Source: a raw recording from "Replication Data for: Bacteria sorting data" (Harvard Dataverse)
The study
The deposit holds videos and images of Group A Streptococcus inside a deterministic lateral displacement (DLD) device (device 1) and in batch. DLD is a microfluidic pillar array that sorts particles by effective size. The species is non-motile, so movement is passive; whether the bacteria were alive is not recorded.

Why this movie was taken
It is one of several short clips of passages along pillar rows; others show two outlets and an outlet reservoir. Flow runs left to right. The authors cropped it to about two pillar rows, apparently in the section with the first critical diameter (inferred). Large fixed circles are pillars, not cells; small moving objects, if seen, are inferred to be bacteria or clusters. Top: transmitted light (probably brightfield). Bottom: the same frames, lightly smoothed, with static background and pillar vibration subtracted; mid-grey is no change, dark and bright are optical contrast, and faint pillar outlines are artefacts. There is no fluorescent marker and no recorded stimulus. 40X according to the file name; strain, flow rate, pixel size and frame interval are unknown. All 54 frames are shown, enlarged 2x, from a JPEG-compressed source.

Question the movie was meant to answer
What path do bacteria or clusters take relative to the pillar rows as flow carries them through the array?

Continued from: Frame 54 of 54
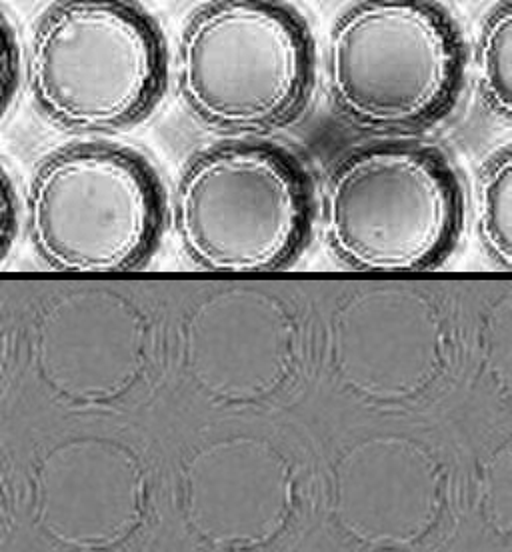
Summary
Group A Streptococcus is non-motile, so flow alone moves it through the pillar array. In DLD generally, a small particle follows its streamline and occasionally slips between pillars (zigzag), while one with a large enough effective radius is pushed sideways by pillars and keeps its lane (bumping). Cocci that stay joined after division could therefore sort differently from single cells.

The frame interval is unknown, so times are frame numbers. The lane is empty in frame 1. One probable bacterium or cluster appears at the upstream edge in frame 2, low in the lane. It moves about twice as fast in the three narrow passages (about frames 11–14, 26–29 and 40–43) as in the openings, and is about halfway across successive ones near frames 5, 19, 33 and 47. In those four openings it lies about 13%, 8%, 4% and 6% of a pillar spacing below the lane's midline: it moves away from the lower row, then comes slightly back. It leaves along the same lane, which is empty by frame 54. No sticking, break-up or full tumble is seen.

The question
The movie answers this partly. One probable bacterium or cluster stays in its lane along the pillar rows, rising into narrow passages and sinking after them. It crosses four lower-row openings without turning in (about frames 2–8, 16–23, 30–37 and 45–52), so its local path is clear.

Its sorting mode is not. The authors filed the clip as "displaced", which agrees with the lane-keeping, but the clip alone does not show displacement by pillars. The particle passes each crest close to mid-passage, with no resolved contact, and its height changes from pillar to pillar. In another clip of the dataset, an elongated particle passes three successive crests at nearly the same height and much nearer the lower pillars, as expected for bumping. Streamline-following within a longer zigzag therefore remains possible here: one array used to sort bacterial clusters had a period of 60 pillars (PMC13118485), far more than are in view, although the period of this array is unknown. One particle, of uncertain identity and cell number, cannot represent the population.

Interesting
First, the particle takes about 14 to 15 frames per pillar each time, without pausing. It probably did not adhere detectably to the pillars, although surface proteins and pili help this species adhere and form biofilms (PMC10974102). I am fairly sure of the regular transit, but not of its cause, since clearance alone would prevent adhesion. Tracking many cells on coated and uncoated pillars, at several flow rates, would test this.

Second, the body fades, stretches or tilts near passages and becomes compact in openings. A pair or short chain could be realigning with converging flow, changing its effective width. My confidence is low because pillar fringes repeat there too, and a shaded part of the field dims the particle around the third opening. Fluorescently stained cells of known chain length, filmed with short exposures beside spherical beads, would separate these.

Third, the shift toward the midline and the partial return could reflect rotation of an elongated cluster, differences between pillars, or occasional displacement by them; a steadily tilted stream alone would not reverse. Shape is known to make paths through such arrays hard to predict (PMC13118485). My confidence is low, since this rests on one particle and blurred pillar edges. Small tracers would map the streamlines, and comparing single cocci with chains would test shape.

